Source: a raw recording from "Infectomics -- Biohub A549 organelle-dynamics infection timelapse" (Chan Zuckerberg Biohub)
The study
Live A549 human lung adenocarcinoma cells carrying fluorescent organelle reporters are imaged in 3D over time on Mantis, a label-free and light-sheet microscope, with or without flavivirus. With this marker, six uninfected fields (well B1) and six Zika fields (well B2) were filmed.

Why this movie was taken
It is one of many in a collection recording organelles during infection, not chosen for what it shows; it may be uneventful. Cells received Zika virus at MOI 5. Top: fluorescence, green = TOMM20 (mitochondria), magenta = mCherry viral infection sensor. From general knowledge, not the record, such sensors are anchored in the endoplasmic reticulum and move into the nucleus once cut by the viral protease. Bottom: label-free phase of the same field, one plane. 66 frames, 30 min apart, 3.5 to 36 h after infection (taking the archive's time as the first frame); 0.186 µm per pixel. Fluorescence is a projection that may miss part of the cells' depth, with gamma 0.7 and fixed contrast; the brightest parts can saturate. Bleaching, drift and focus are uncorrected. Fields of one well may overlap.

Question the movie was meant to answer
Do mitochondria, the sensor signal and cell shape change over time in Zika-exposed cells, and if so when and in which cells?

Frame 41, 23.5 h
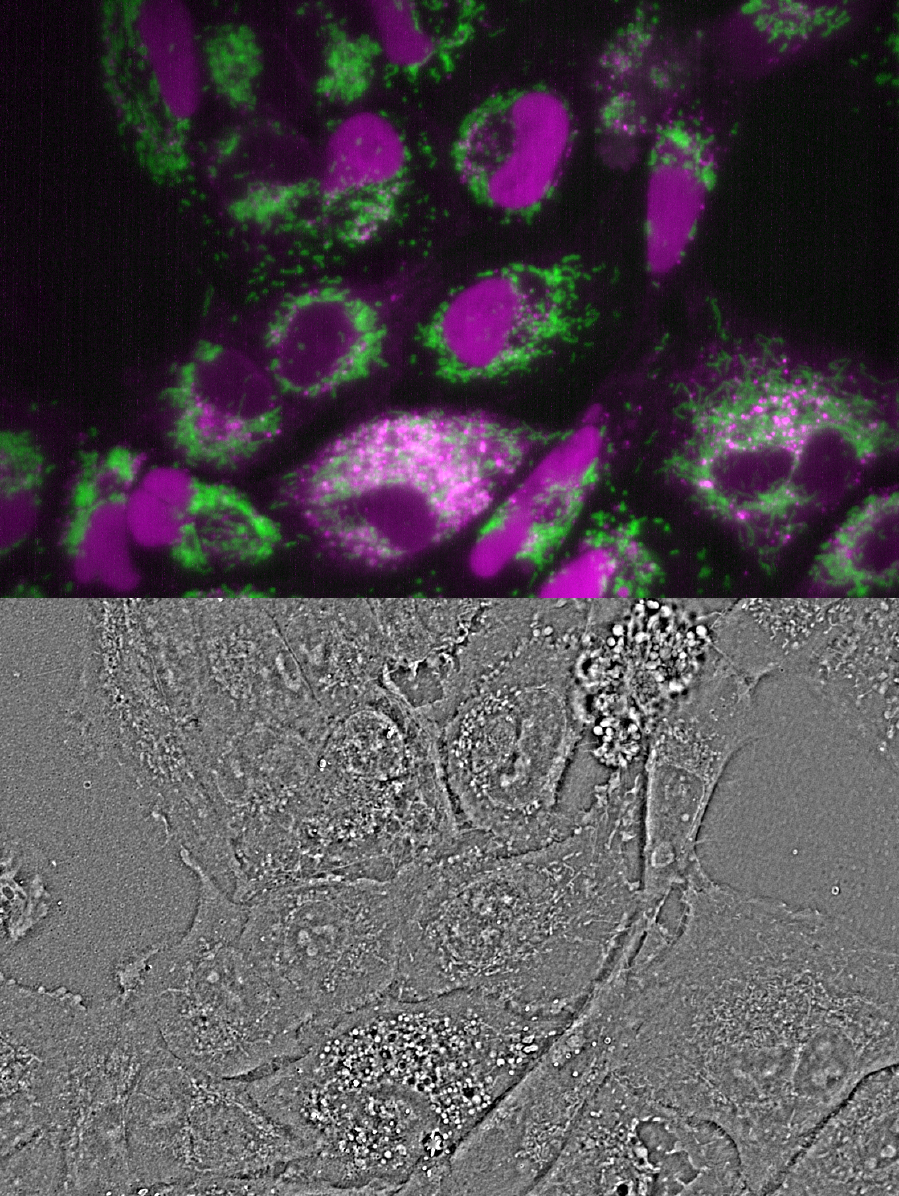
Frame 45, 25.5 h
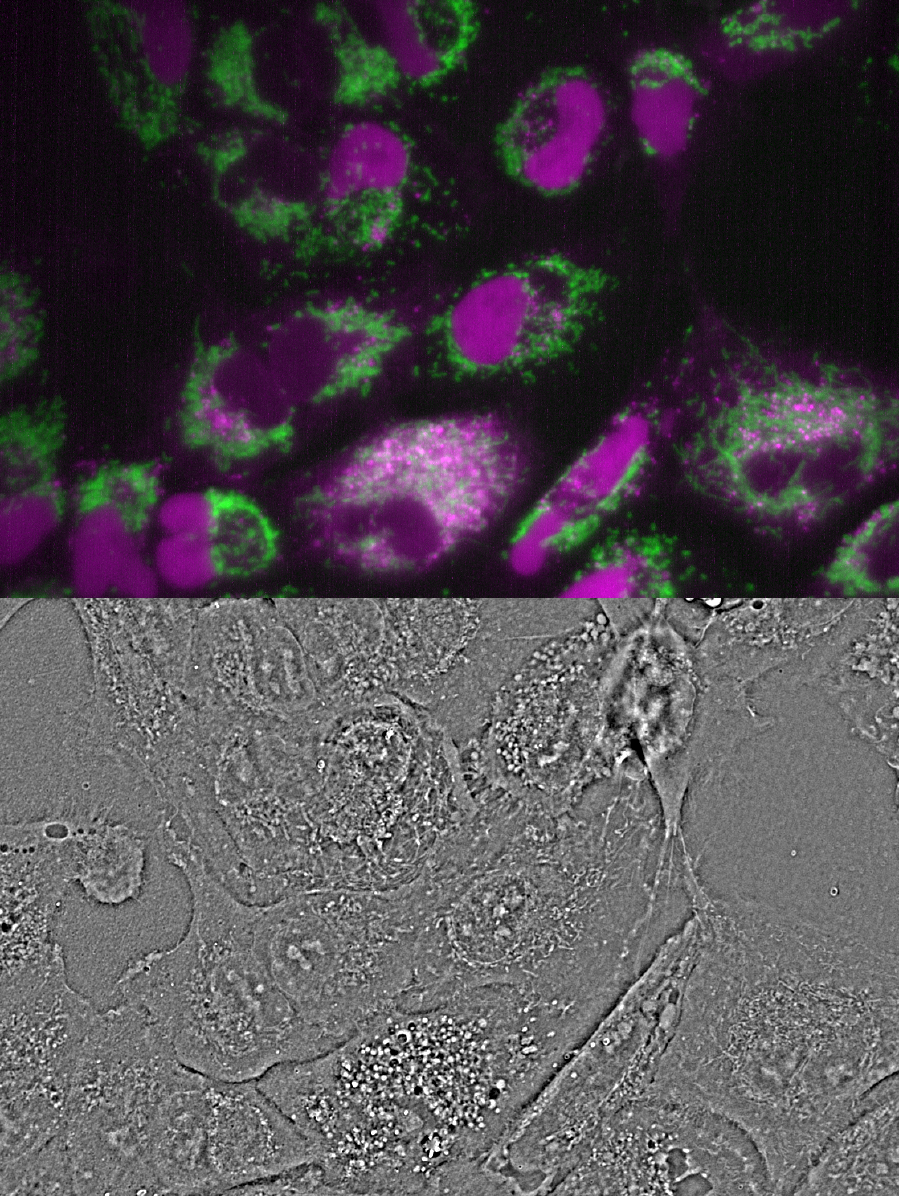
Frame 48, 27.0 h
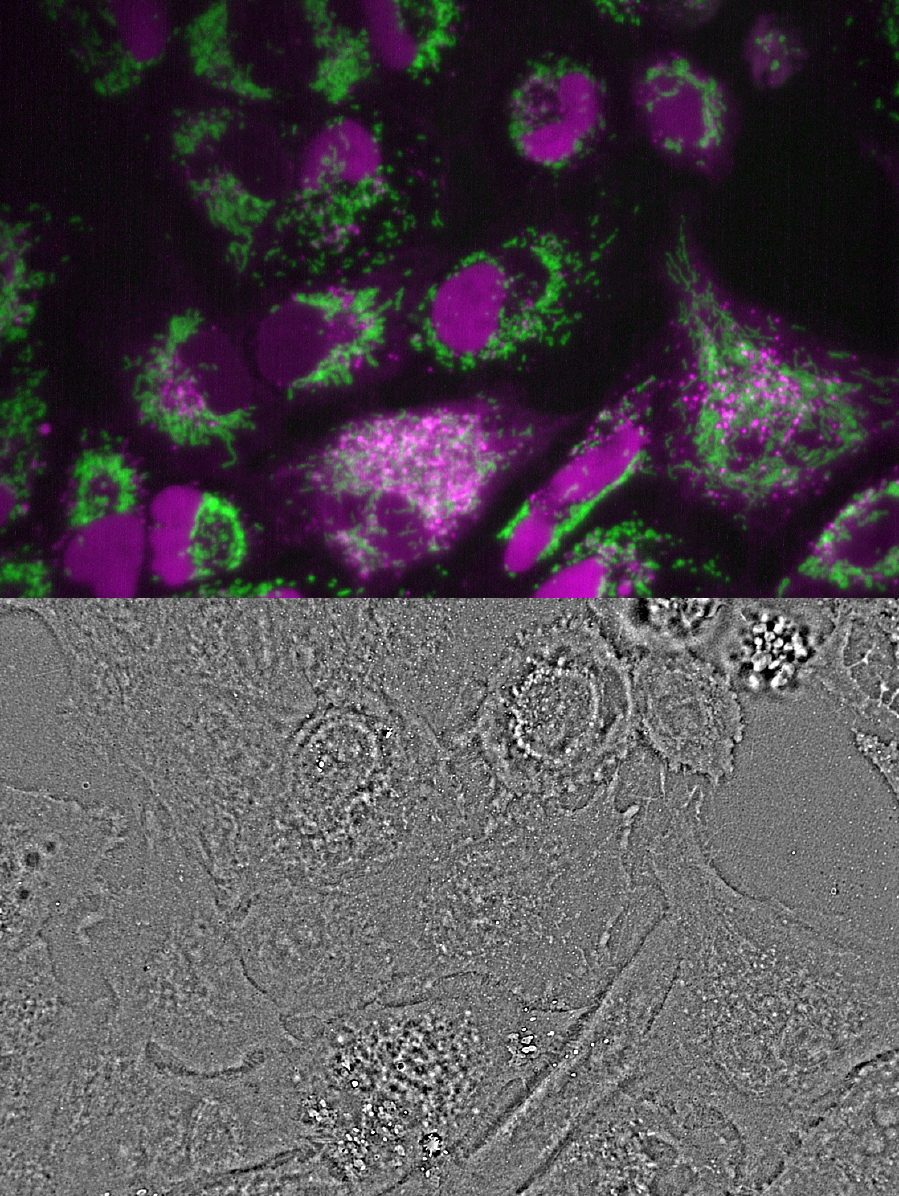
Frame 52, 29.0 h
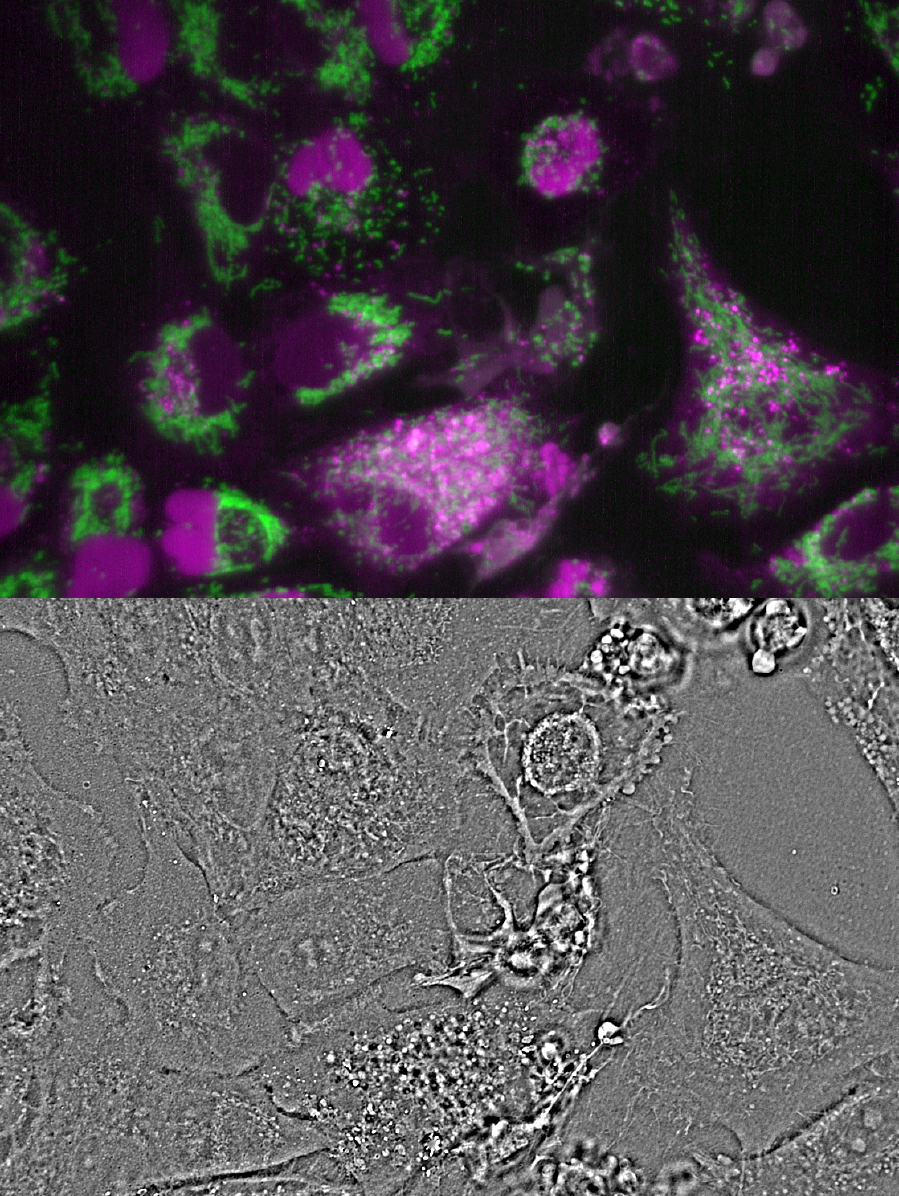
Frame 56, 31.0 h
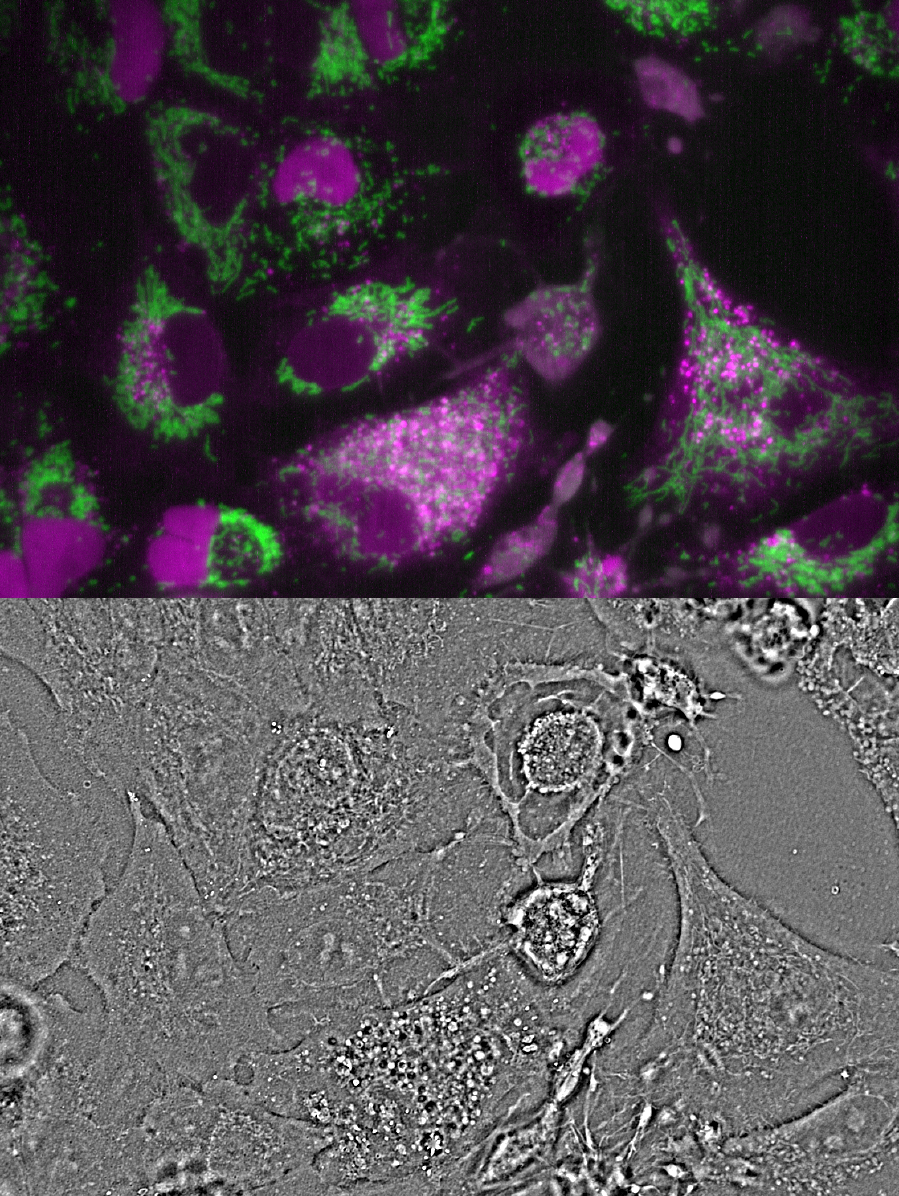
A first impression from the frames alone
A dense mitochondrial ring persists about seven hours beside a cleft nucleus and is intact shortly before death. TOMM20 forms a tight bright ring enclosing a pocket that still holds scattered puncta, unlike the empty clearing in the round cell. It is stable from 25.0 to 32.0 h and the cell collapses by 32.5 h. The rest of the mitochondrial network seems drawn into the ring. Inference: mitochondria may be packed against a cytoskeletal cage around the replication region or centrosome. There may therefore be two kinds of pocket, one stable and one expanding.

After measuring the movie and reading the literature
Mitochondria ring a pocket in Zika-exposed cells
In one Zika-exposed cell, followed closely, mitochondria bordered a pocket beside a dented nucleus for about seven hours before the cell died; similar pockets in other Zika-exposed cells fit the known virus factory, but its contents were not labelled here.

What could not be tested comes first. No label marks ER, viral RNA, centrosome or vimentin, no volume is available, and my blind detector missed the target cell in both runs. What the pocket contains, and what holds the ring, are therefore inference.

What is seen: in one lower-left cell, mitochondria border a pocket about 8-12 µm wide, against the flat side of a cleft nucleus carrying the infection sensor. The pocket was present in 10 of 10 frames sampled between frames 44 and 58, with radius 4.1-6.0 µm. Phase, a single plane, shows a matching granular rim in several frames. The rim is rarely fully closed, its interior brightens again after frame 44, and closure is lowest in the last frame before collapse. So the ring persists, but it is neither unchanged nor strictly intact before death.

The onset is less certain. One measure falls from mostly 0.9-1.3 before frame 39 to 0.5-0.6 by frames 41-45, but some earlier masks include a neighbour's mitochondria. The second measure already gives 0.36-0.44 at frames 34 and 38, close to the later 0.27-0.38. By eye the centre does clear between frames 37 and 42.

Four further hand-picked cells, in this and two other Zika movies, have comparable pockets. In a shuffled gallery, 7 of 61 candidates from Zika movies were called pockets, one doubtful; 0 of 50 from uninfected movies were clear, but 3 were ambiguous. Counting those removes most of the contrast, and bright nuclei partly unblind the reader. All Zika fields share one well.

The best explanation is the Zika replication compartment (about 0.75). Electron microscopy already describes mitochondria surrounding viral factories in one infected glioblastoma line (PMC8435300), and light microscopy a toroidal viroplasm beside a bean-shaped nucleus (PMC8699624). The size fits reported compartments (PMC10754076). Projection of a domed cell remains possible (about 0.12): the interior puncta may lie above or below. Ordinary juxtanuclear clearing is a further rival (about 0.10).

Two kinds of pocket are not supported: in five cells radii overlap and emptiness varies from cell to cell, although growth was not followed in all. Nor does the ring predict death: 3 of 5 measured pocket cells collapsed by frame 59 and 2 were still present near frame 60.

The record holds no results, and no paper for this dataset was found. What is left as new is live timing in one A549 cell.

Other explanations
1. Projection of a thick cell, with mitochondria stacked at the edge of a domed cytoplasm: about 0.12. For: only a projection is available, interior puncta, polar core/peak already 0.36-0.44 at frames 34-38. Against: phase, a single plane, shows a similar rim, and the cell does not look rounded in phase before frame 58. Not excluded.
2. Ordinary juxtanuclear clearing (centrosome, Golgi) or crowding: about 0.10. For: crowded position; ambiguous uninfected crops 34, 55, 109. Against: no clear equivalent seen in three uninfected movies.
3. Part of the nucleus or a vacuole: about 0.03. Against: pocket red 0.10-0.13 versus nuclear red 0.24-0.38, and no clear vacuole in phase.
4. Two kinds of pocket, stable and expanding: not supported. In 5 cells radii overlap (3.9-6.2 µm) and core/peak runs from 0.16 to 0.38, but growth was not followed in the other cells and the empty round-cell pocket the reader named was not measured, so this is not refuted either.

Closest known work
Nearest: PMC8435300 (opened, passages): Zika in glioblastoma cells by electron microscopy; mitochondria surround viral factories and are not inside in one line, but lie close to altered ER in another. Same: mitochondria around a factory. Differs: fixed, other cell type. Left as new: only live timing in single A549 cells, shown for one cell.
PMC8699624 (opened, passages): toroidal viroplasm beside a concave nucleus, centrosome at the core, microtubules around. Retrieved passages do not describe a mitochondrial ring.
PMC13517270 (opened, passages): NS3 builds a compartment-like structure; microtubule cage; no mitochondrial ring in retrieved passages.
PMC10754076 (opened, passages): live super-resolution of ER gathering into perinuclear compartments of 50-300 µm². The pocket here (radius 4-6 µm, roughly 50-115 µm² if round) fits.
PMC12968617 (opened, passages): vimentin cage in DENV/ZIKV infection.
PMC7381349 (opened, passages): TOM20 staining, fragmentation at 48 h.
PMC5850402 (opened, passages): live Zika protease reporter moving to the nucleus; supports reading the sensor as infection.

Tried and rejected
Two ray-based hole detectors were meant to give a blind infected-versus-control count. Both missed the target cell because of its interior puncta, and most candidates were nuclei or gaps between cells. Crops called at frame 46: 7, 31, 66, 73, 76, 110, and 102 (doubtful, ring may enclose the nucleus); crop 63 left undecided; uninfected crops 34, 55, 109 ambiguous. Nuclear area over time is unusable. Distance-transform values at frames 34, 38 and 49 are affected by mask errors.

